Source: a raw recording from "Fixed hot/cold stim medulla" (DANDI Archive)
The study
Two-photon calcium imaging in live larval zebrafish while the water flowing past them is warmed and cooled, to ask how neurons of the medulla (hindbrain) represent hot and cold. Optical planes were recorded one after another, each during its own run of the same sequence.

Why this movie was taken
It is one plane (index 5) of fish 89, 7 days old, nac -/-; Elavl3-H2B:GCaMP6s. The indicator is in neuronal nuclei: each small spot is a nucleus, brighter when its neuron is active. One grey panel, aimed at the medulla but possibly including neighbouring regions; 0.893 µm pixels, 171 frames, 0-1068 s. Temperature (°C, approximate): 24.8 at 0 s; 18.2 by 76 s; 25.6 at 101 s; 24.1 at 134 s; 31.4 at 158 s; 28.7 at 192 s; 34.8 at 220 s; near 32.5 at 247-315 s; cooling to 17.8 by 412 s, held to 496 s; near 25.3 at 539-623 s; 33.2 at 663 s, then near 32.4 to 739 s; near 25 at 803-863 s; near 18 at 917-969 s; near 30 at 1004-1017 s; 25.3 at 1049 s; 31.3 at the end. Each frame averages 6.3 s, hiding fast events; slight smoothing, fixed contrast, no motion or bleaching correction; focus may drift. Not chosen for its content; may be uneventful.

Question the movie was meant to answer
Does the brightness of nuclei in this plane change with water temperature, and if so, which nuclei, where and when?

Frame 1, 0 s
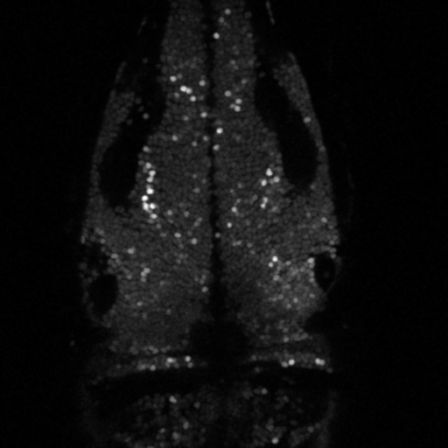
This is the hindbrain of a live larval zebrafish, probably seen from above, with thousands of neurons packed on either side of the midline. It probably tapers at one end toward the spinal cord, while the transverse cell bands at the other end suggest cerebellum and neighbouring midbrain. The dark lateral areas are probably neuropil, which nuclear GCaMP6s leaves unlabelled, though some may be gaps in the tissue. In larval zebrafish, trigeminal and other somatosensory neurons detect water temperature and pass it to hindbrain circuits, which other work shows include cells driven by warming or cooling and cells tied to swimming. Spiking admits calcium, which reaches the nucleus and brightens the indicator over seconds, so brief bursts will be blurred. The coming cold and heat ask which cells follow temperature level, its rate of change, or neither.

At 24.8 °C, most neurons show only dim fluorescence, while a sparse minority is bright. These form a row beside the lateral dark zone on one side, with a looser counterpart opposite, plus scattered cells toward the tapering end and in the transverse band. One caudal-to-cerebellum lateral patch is brighter than its partner, perhaps because the plane is tilted. Bright nuclei may be tonically active or simply express more indicator; one frame cannot separate these, nor assign any to temperature.

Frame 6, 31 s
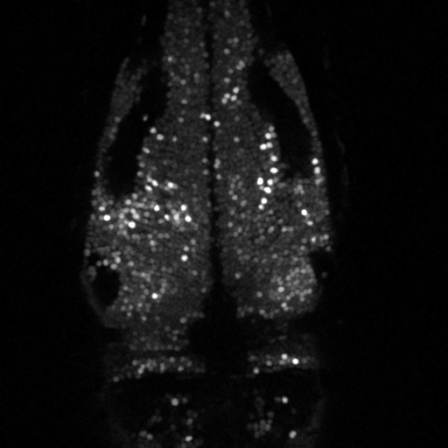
Between 19 and 31 s, a group of hindbrain neurons becomes active, mostly on one side. At the cerebellar end of the dark lateral zone, a band running from the lateral edge toward the midline begins brightening at 25 s and recruits more nuclei by 31 s. Opposite, only a few lateral cells clearly join by 31 s, and both lateral patches nearer the cerebellum brighten modestly. Neighbouring bright rows keep the same layout from 19 s, so this is probably calcium entry rather than new cells drifting into focus.

Water cools from 24.8 °C to 18.2 °C by 76 s, so these may be cooling-driven neurons, but the onset of cooling is not given. A swim or turn command could also recruit cells asymmetrically; a return of the response during later cooling would favour temperature.

Most earlier change (0–13 s) looks like shifting depth. The second lateral row now matches or exceeds the first, so their initial asymmetry was probably partly plane position, not activity.

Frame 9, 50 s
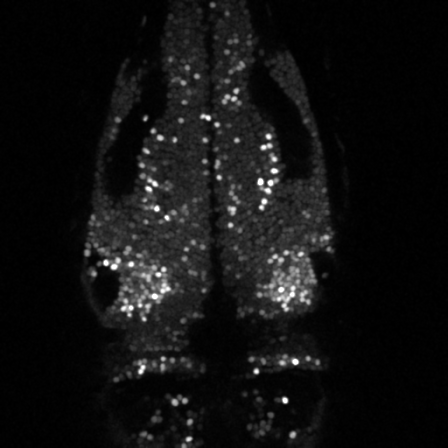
Activity is shifting between two hindbrain populations. The one-sided band beside the lateral dark zone falls at 38 s and is nearly silent by 44 s, with the few opposite lateral cells fading too. That fall is probably indicator decay after spiking stopped near 31 s. Meanwhile, neurons in both lateral patches nearest the cerebellum brighten steadily and recruit neighbours through 50 s. The bright lateral rows stay in place throughout, so a focus shift is unlikely to explain opposite changes in adjacent regions.

The water is probably still cooling toward 18.2 °C by 76 s, so the band does not behave like a monitor of cold level. A response to cooling onset or a brief, lateralised motor command fits better. The slow, nearly symmetric build-up in the patches suits a signal that accumulates with cold, although sustained swimming or arousal could also drive it. A hold at 18 °C should help separate these. A few paramedian and caudal cells also brighten by 50 s.

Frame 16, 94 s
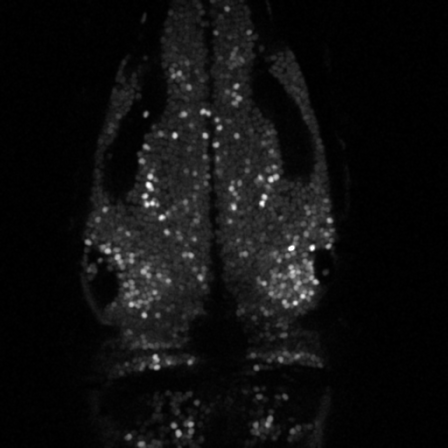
Neurons of both lateral patches near the cerebellum keep gaining activity as the water cools, then lose it as the water rewarms. They brighten and recruit neighbours through about 75 s, close to the 18.2 °C minimum at 76 s, stay strong at 82 s, then fade at 88 and 94 s, more deeply on one side. Small paramedian clusters toward the spinal cord likewise brighten at 75 s and dim afterwards. This favours cold-driven input over a brief motor command, although one cycle cannot exclude arousal or swimming. Slow nuclear calcium clearance probably delays the visible fall.

Depth also seems to shift from about 75 s: the lateral rows lose or rearrange nuclei, especially toward the spinal cord, and different midbrain cells appear. Some dimming may therefore be focal, and the rows no longer serve as a stable reference. A few lateral nuclei beside the less-faded patch stay bright or brighten at 88–94 s, possibly warming-driven. The early one-sided band does not return on rewarming.

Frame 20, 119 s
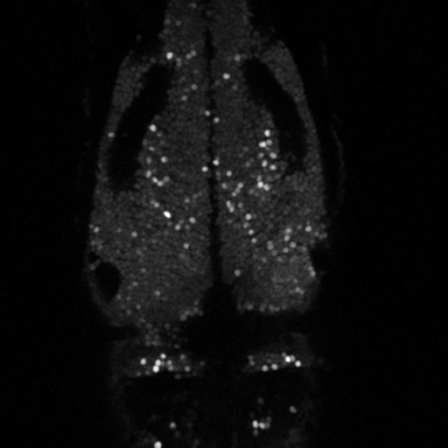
The neurons of both lateral patches near the cerebellum fall nearly silent as the water returns to about 25 °C. The already weaker patch loses most of its signal by 101 s. The other dims by 101 s and drops steeply by 107 s, leaving only a faint haze and a few brighter nuclei by 119 s. Both therefore end dim near the starting temperature, which fits the loss of a cold drive. Nuclear GCaMP6s decays within about 4 s (PMC8154985), so a fall spread over some 25 s probably follows the neurons rather than the indicator.

The focal plane is clearly still moving, though. The lateral dark zones change shape, and bright nuclei along the rows, midline and midbrain are progressively replaced, so some patch cells probably left the plane rather than fell silent. The later cold hold is a better test.

On the spinal-cord side of the weaker patch, two adjacent lateral nuclei, dim at 88 s, become bright at 101–107 s and fade by 119 s. They may be driven by warming, although the moving plane could have exposed them. The lateral nuclei I suggested beside the other patch fade by 107 s, weakening that idea there.

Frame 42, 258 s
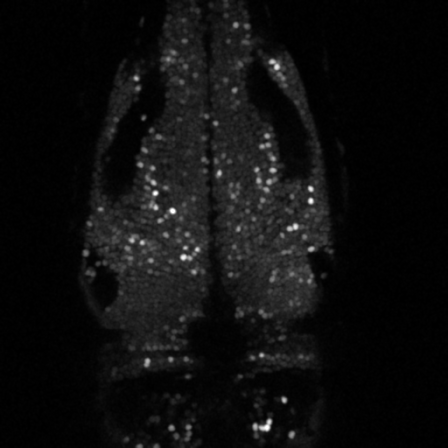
Heating recruits lateral hindbrain neurons on both sides, next to the region of the earlier cold-associated patches. Only a few brighten at 163 s, after the first warm peak (31.4 °C at 158 s). About twice as many are bright by 214 s, near 34 °C, in a closely matching tissue plane, so a depth change alone does not explain them. Most fade by 258 s although the water stays near 32.5 °C. This suggests a high threshold, sensitivity to rapid heating, or adaptation. If these cells overlap the cold patches, that region may signal strong thermal challenge rather than cold alone.

At 220 s, as the water peaks at 34.8 °C, neurons of one lateral row and the column beside it flare within one frame, with fewer opposite, and settle by about 232 s. A brief swim or arousal response to the heat is likely.

Neurons in the caudal strips outside the dark zones brighten from 232 s and more clearly by 258 s, either as a slower heat response or because the plane has shifted.

Paramedian clusters toward the spinal cord brighten at 144 and 188 s but dim at 163 and 214 s. Heat may suppress them, but tissue outlines move with each warming and cooling, so the plane may do the same.

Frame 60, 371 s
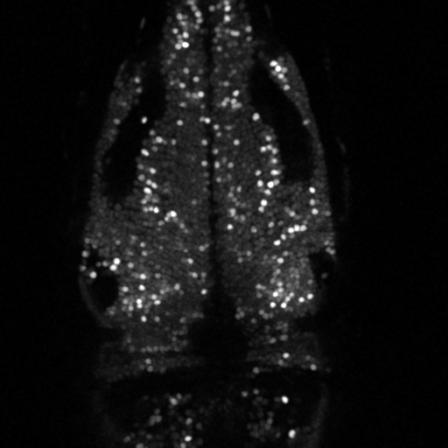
Cooling from the warm hold re-engages the two populations seen in the first cold pulse. The lateral patches near the cerebellum stay nearly quiet through 333 s, recruit scattered nuclei on both sides at 352 s, when the water is near 27 °C, and by 371 s, near 24 °C, reach about two-fifths of their rise in the first cold pulse. Neurons toward the spinal cord lead slightly, already brightening by 333 s and forming bright clusters by 352 s. Their return strengthens the case for a cooling-related drive.

The patches were dim near 25 °C after the first rewarming, so falling temperature, or cooling relative to an adapted warm state, may matter more than absolute cold. That comparison is insecure, though, because a different tissue plane was in view then.

Before the patches respond, both lateral rows and the columns beside them flare for about one frame at 295 and 308 s in steady heat, and again at 327 s with the tissue smeared. These are probably swim attempts or arousal rather than temperature signals.

Midbrain nuclei are replaced, so the plane moves again, but nearby lateral-row cells largely persist from 333 s, making focus alone an unlikely cause of the patches' rise. One caudal strip brightens further during cooling, weakening my suggestion of a slow heat response there.

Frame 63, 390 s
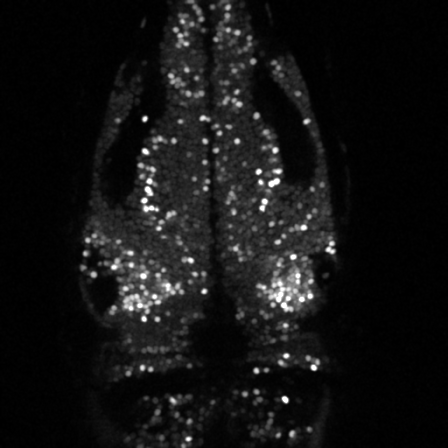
Neurons of both lateral patches near the cerebellum keep adding activity as the water cools toward 17.8 °C. Cells already active at 371 s brighten step by step, and dimmer neighbours between them join, so by 390 s each patch is a dense cluster of bright nuclei. On one side, recruitment also spreads toward the lateral edge at 383 and 390 s. The smooth, bilateral rise suits a cold-related drive that either grows as temperature falls or is integrated over time, with slow nuclear calcium handling adding to the ramp. Since the water is still cooling, level and rate remain inseparable until the hold.

Paramedian neurons toward the spinal cord stay active, and one cluster there brightens further. The caudal strip that had brightened during cooling instead dims steadily, so its response is transient or partly focal, not sustained by cold. Some cells in one lateral row and a nearby diagonal row also fade, suggesting modest drift, but many row cells persist, so drift alone poorly explains the patches' rise.

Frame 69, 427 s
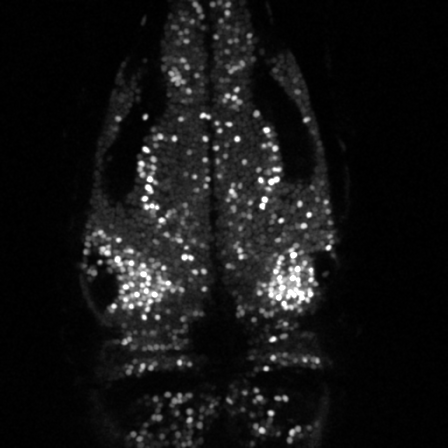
Neurons of both lateral patches near the cerebellum reach their strongest activity yet as the water arrives at 17.8 °C (412 s), and they hold most of it into the cold plateau. Their nuclei brighten through about 415 s, filling in toward the spinal-cord side of each patch, most clearly in the more compact one. Activity then levels off through 427 s, with at most a slight dimming in the compact patch. A purely rate-driven input should have ended by now, and nuclear GCaMP6s, with a decay of about 4 s (PMC8154985), would already show most of that loss after 15 s of hold. This favours a signal of cold level, or an input that adapts slowly; the rest of the hold is the real test.

Paramedian clusters nearest the spinal cord dim while one slightly farther forward stays active, so that population is not uniform. A few scattered cells between one lateral row and its patch brighten. Midbrain and transverse-band nuclei are replaced, especially from 408 s, so drift may explain some of these smaller changes, although the lateral rows largely persist.

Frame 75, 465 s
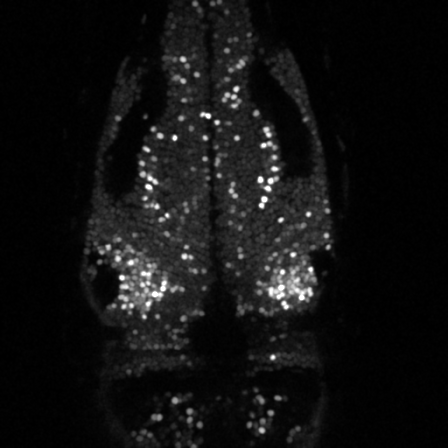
Neurons of both lateral patches near the cerebellum keep firing through 53 s of steady cold at about 17.8 °C, though less strongly than at their peak. Both remain dense with bright nuclei at 465 s, whereas on the first rewarming they fell nearly silent within about 30 s, so slow calcium clearance alone poorly explains this persistence. That favours a sustained signal of cold level, or of cooling relative to the earlier warmth, over pure sensitivity to falling temperature. The gradual dimming, clearest on the spinal-cord side of the more compact patch, probably reflects partial adaptation.

Paramedian neurons diverge further: the caudal cluster on one side loses most of its activity, while its opposite, slightly more forward counterpart stays bright. Scattered cells between one lateral row and its patch also fade, suggesting a transient response. However, nuclei in the transverse bands and midbrain disappear and the lateral rows rearrange slightly, so continuing drift may account for some of these losses, including within the patches.

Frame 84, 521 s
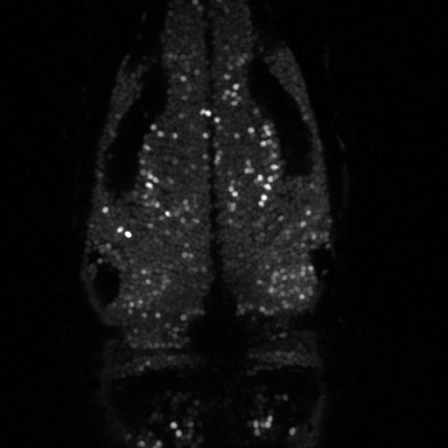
Neurons of both lateral patches near the cerebellum lose their activity as the water rewarms, after holding it for most of the cold plateau. Both patches stay dense with bright nuclei through 484 s, dim slightly by 490–496 s as the hold ends, and then fall together. By 521 s one keeps about a third of its bright nuclei and the other a little over half, so they differ by only about a frame. Sustained firing through the hold, then loss on rewarming, strengthens a cold-level signal. Midbrain nuclei are replaced and the lateral rows dim from 515 s, so focus probably contributes, although many row cells persist.

A one-sided band at the cerebellar end of the dark zone flares at 490 s, with paramedian cells opposite, and fades by 503 s. It resembles the 31 s event but comes during steady cold, favouring a brief motor command over cooling onset.

On the spinal-cord side of the faster-fading patch, one lateral nucleus lights up at 515 s and its neighbour by 521 s. They are the same pair that lit up at 101–107 s, during the first rewarming. The repeat makes a warming-driven response more likely, though the plane has also returned close to where it was then.

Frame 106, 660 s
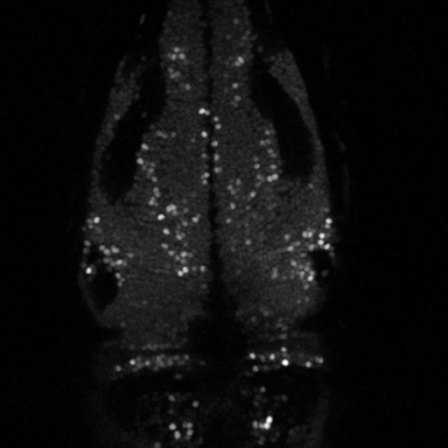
Heating again recruits lateral hindbrain neurons on both sides, this time from a settled 25 °C baseline. Both cold-associated patches are nearly silent by 547 s and stay quiet through the hold. The plane has left the one imaged in the cold, but by about 628 s it drifts back near the one seen at 25 s and the patches are still quiet, so their activity does not persist without cold. The warming-linked lateral pair stays bright to 540 s, as warming ends, and relights more weakly at 635–641 s. By 660 s, near 33 °C, bright clusters line the lateral edges on the spinal-cord side of the patches. Fewer than half as many were bright near 31 °C at 163 s, in a closely matching plane, which favours a real heat response. The patch centres stay dim, so heat and cold probably engage adjacent, largely separate populations, weakening my idea of a shared thermal-challenge signal.

At 553 s, just after warming ends, many neurons flare for one frame, mostly in one half of the hindbrain, probably with a swim or arousal. A one-sided column between the lateral row and midline stands out at 647–660 s, but the same nuclei were bright when this plane was in view at 157–170 s, so depth may explain it. Caudal paramedian clusters flare at 584–591 s and transverse-band neurons brighten during the hold, at constant temperature, through spontaneous activity or drift.

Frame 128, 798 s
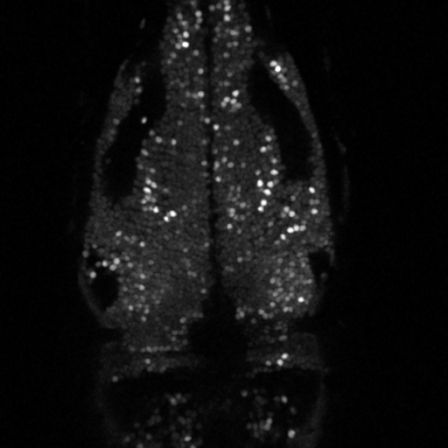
Cooling out of the heat re-engages neurons of both lateral patches near the cerebellum. They stay quiet through 766 s, a few brighten at 773–785 s as the water falls through about 28 °C, and many are moderately active by 798 s, near 26 °C. In a closely matching plane during the previous cooling (352–364 s) they were about as bright at these temperatures, so recruitment begins near 27–28 °C on both falls. That fits either a threshold for temperature level or cooling relative to an adapted warm state. Their silence near 25 °C after rewarming does not decide between them, because a different plane was in view then. Neurons toward the spinal cord rise over the same period, and lateral-row cells also brighten, so arousal or swimming may contribute.

Earlier, the lateral heat clusters peak at 666 s within a brief, wider event that includes paramedian neurons and slight tissue smear, then mostly fade by 685 s despite continued warmth. Adaptation is likely, although the plane shifts at the same time. At 697 s neurons between one lateral row and the midline flare for one frame, on the side of the compact patch. The caudal strips brighten from about 700 s, as in the first warm hold, but the same planes return too, so a slow heat response remains unproven; one strip stays active through cooling while the other weakens by 798 s.

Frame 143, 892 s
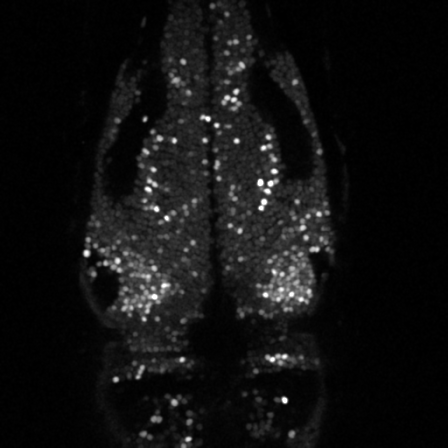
Neurons of both lateral patches near the cerebellum partly adapt while the water holds near 25 °C, then fire much more strongly as it cools toward 18 °C. Scattered bright nuclei dim from 817 to 829 s, and despite a modest return at 842 s both patches are subdued at 861 s, about as bright as in a well-matched plane near 24 °C at the start of the recording. Clusters then brighten at 880 s, and by 892 s both patches are dense with bright nuclei. Fading at constant temperature implies a transient response to cooling, while the stronger second response suggests added drive from colder water; the two probably combine. The lateral rows largely persist, so drift alone is unlikely.

Neurons at the spinal end and in the remaining active caudal strip fade by 842 s, as do lateral cells on the spinal-cord side of one patch by 861 s, so those were probably transient cooling or heat-offset responses. One paramedian cluster persists and strengthens with renewed cooling. Transverse-band nuclei also brighten, perhaps with swimming or through a depth change.

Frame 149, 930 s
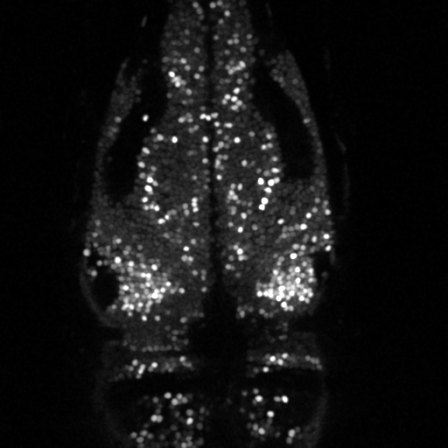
Cold now engages a much wider hindbrain network. Neurons of both lateral patches near the cerebellum keep strengthening as the water reaches about 18 °C at 917 s. The compact patch fills with bright nuclei through 924-930 s, while its partner changes little after about 917 s. This third cold response at a similar temperature reinforces a drive from cold level, although slow nuclear calcium still prolongs the rise.

Neurons elsewhere join later: scattered paramedian cells on both sides brighten from about 911 s, and many nuclei toward the spinal cord brighten by 917-930 s. At 924-930 s the midline end of one diagonal row also lights up. This delayed spread probably reflects cold signals reaching premotor or arousal circuits, though swimming was not recorded. The spinal-end return comes without preceding heat, so my heat-offset explanation for that region looks unlikely.

Lateral-row nuclei largely keep their places, so drift alone explains this poorly, but midbrain nuclei are replaced and some new cells may have entered the plane.

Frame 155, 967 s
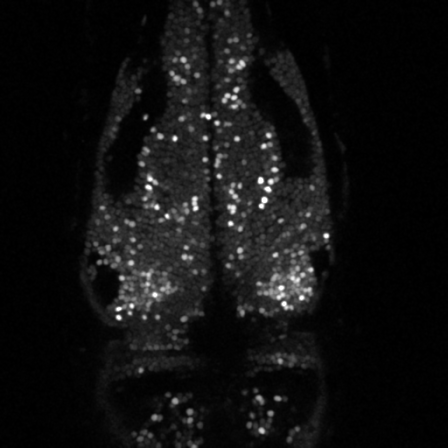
Neurons of both lateral patches near the cerebellum sustain their cold response through most of the hold near 18 °C, then weaken together at its end. One patch dims gradually, while the compact patch stays densely active through 955 s; both lose signal at 961-967 s, though many nuclei remain bright. Sustained firing again supports a cold-level drive. The late fall could be adaptation or the first rewarming, since the temperature times are approximate.

The wider recruitment is shorter-lived: many nuclei toward the spinal cord and in the diagonal row beside the compact patch fade by 955-961 s, while paramedian clusters stay bright. That suits transient arousal or motor drive better than a continuous cold signal.

At 967 s, scattered cells brighten on the spinal-cord side of the dimmer patch, from the lateral edge toward the midline, much like the 490 s event, also late in a cold hold. This could be early warming input or a motor command. Transverse-band nuclei vanish and one lateral row thins, so modest drift probably contributes.

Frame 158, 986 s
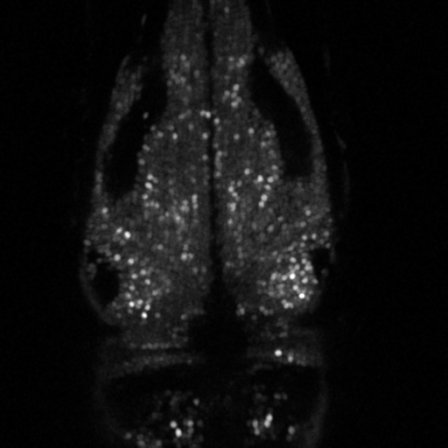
Neurons of both lateral patches near the cerebellum lose cold-associated activity as the water rewarms steeply from about 18 °C toward 30 °C. They change little at 974 s. One patch then thins by 980 s and is reduced by 986 s to scattered bright nuclei over a faint haze, while the compact patch dims somewhat less and stays dense. This repeats the earlier slightly unequal decline and fits withdrawal of the cold drive.

On the spinal-cord side of the faster-fading patch, a pair of lateral nuclei stands out brightly at 986 s. The same two nuclei lit up on the two earlier rewarmings from cold, at 101–107 s and 515–521 s, which strengthens a warming-driven response there.

The tissue smears along the body axis at 986 s, so the widespread dimming of the lateral rows and paramedian cells is probably largely motion, perhaps from a swim attempt. Single nuclei brightening in the transverse band and midbrain may be focal.

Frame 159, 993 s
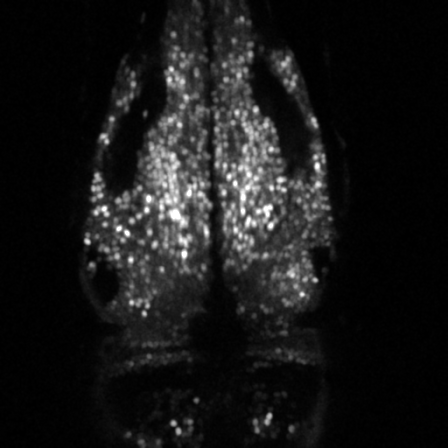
A near-synchronous burst recruits neurons through most of the hindbrain as the water warms steeply from about 18 °C toward 30 °C. Within one frame, hundreds of previously dim nuclei brighten on both sides, from the spinal end to just short of the cold-associated patches, densest between the midline and lateral rows. Movement stretches many of them along the body axis, so the streaked columns are partly smear. The caudal strips and lateral edges join too. Many midbrain nuclei keep their places and brightness, so drift or a gain change cannot explain the recruitment.

Earlier heating engaged mainly lateral clusters, so this is probably a vigorous swim or struggle with strong arousal. A separate run through another plane of this fish shows an equally wide burst one frame later in the same warming, and two further planes show smaller ones, so the large, fast warming is the likely trigger. Behaviour was not recorded.

Neurons of both lateral patches dim further instead, so general arousal does not simply drive them, which supports a cold-related signal. The lateral pair I called warming-driven now sits among many active cells, making its specificity uncertain.

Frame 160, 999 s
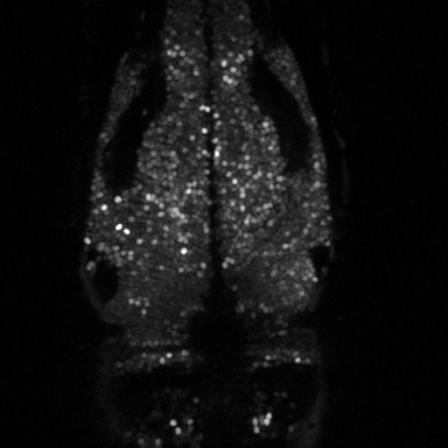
The hindbrain-wide burst collapses within one frame as the water nears 30 °C. By 999 s about three-quarters of the added signal between the lateral rows is gone, although many nuclei there still glow faintly. Nuclear GCaMP6s decays over about 3.5–4 s (PMC8154985), so this is the fall expected once spiking stops. The recruitment was therefore transient, as a brief swim or struggle would be, rather than a sustained response to warmth. Round nuclei replace the stretched ones, which suggests that movement stopped with it. Some nuclei also sit in a new arrangement, so the plane has probably shifted in depth as well.

The bright lateral pair on the spinal-cord side of the faster-fading patch outlasts the burst, with two or three neighbours, which restores some support for a warming-driven response. Several midline cells and clusters toward the spinal end now stand out, through activity or refocusing. The compact patch fades to a haze with few bright nuclei, consistent with continued loss of cold drive.

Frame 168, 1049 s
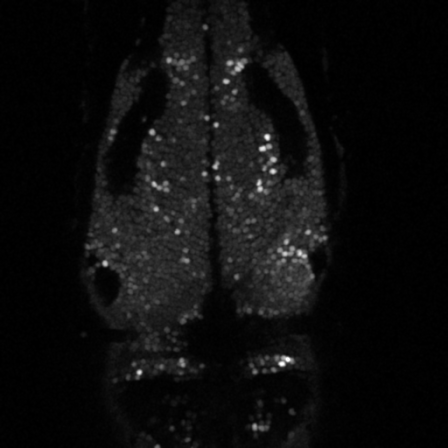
Cooling from about 30 °C toward 25 °C is accompanied by renewed activity in paramedian neurons near the spinal cord, which brighten on both sides at 1024 s after a quiet hindbrain at 1018 s. They have often led the lateral patches during cooling, but they also flared during warming (144 s), a constant 25 °C (584–591 s) and heat (666 s), so they are not a clean cooling signal. At 1030 s they peak inside a second, weaker widespread recruitment, denser in one half of the hindbrain, which is gone by 1043 s. A swim or arousal event would explain this. Runs through other planes of this fish show no matching event at this time, unlike the 993 s burst, so it is probably spontaneous rather than evoked by cooling.

By 1049 s, neurons on the spinal-cord side of the compact cold-associated patch brighten, while its partner stays mostly quiet. This may be an early, one-sided cooling response, but lateral-row and midbrain nuclei are rearranged between 1030 and 1043 s, so the plane moved and refocusing may contribute.

The putative warming-driven lateral pair dims at 1005 s and is lost by 1018 s despite water near 30 °C, so any warming response there is transient.

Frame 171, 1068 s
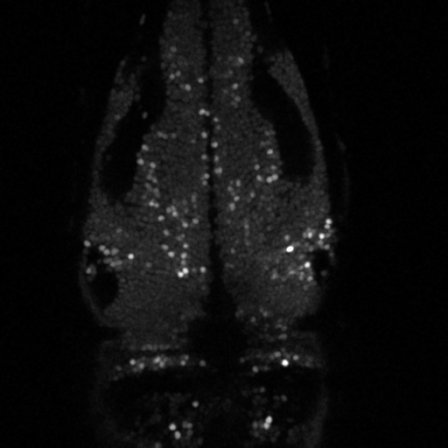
Rewarming from about 25 °C to 31.3 °C shifts activity from cooling-associated cells to lateral, probably heat-associated ones. The cluster on the spinal-cord side of the compact patch weakens by 1055 s and thins further by 1062 s, and paramedian neurons nearest the spinal cord fade over the same period, as expected once cooling ends. By 1068 s, nuclei at the lateral edge beside the compact patch are bright, including one intense cell slightly toward the midline, and a looser group stands out opposite. Fewer were bright in a closely matching plane at 1018 s, when the water was held near 30 °C, so this third lateral recruitment supports a response to heating, while both patch centres stay mostly quiet.

A one-sided column between the lateral row and midline stands out at 1062–1068 s, on the side opposite the compact patch. The same nuclei were bright at 157–170, 647–660 and 1011–1024 s, whenever this plane was in view, so they probably reflect depth rather than a response to warming. One lateral row loses nuclei, the dark zones shift and midbrain cells change as the plane moves back there.

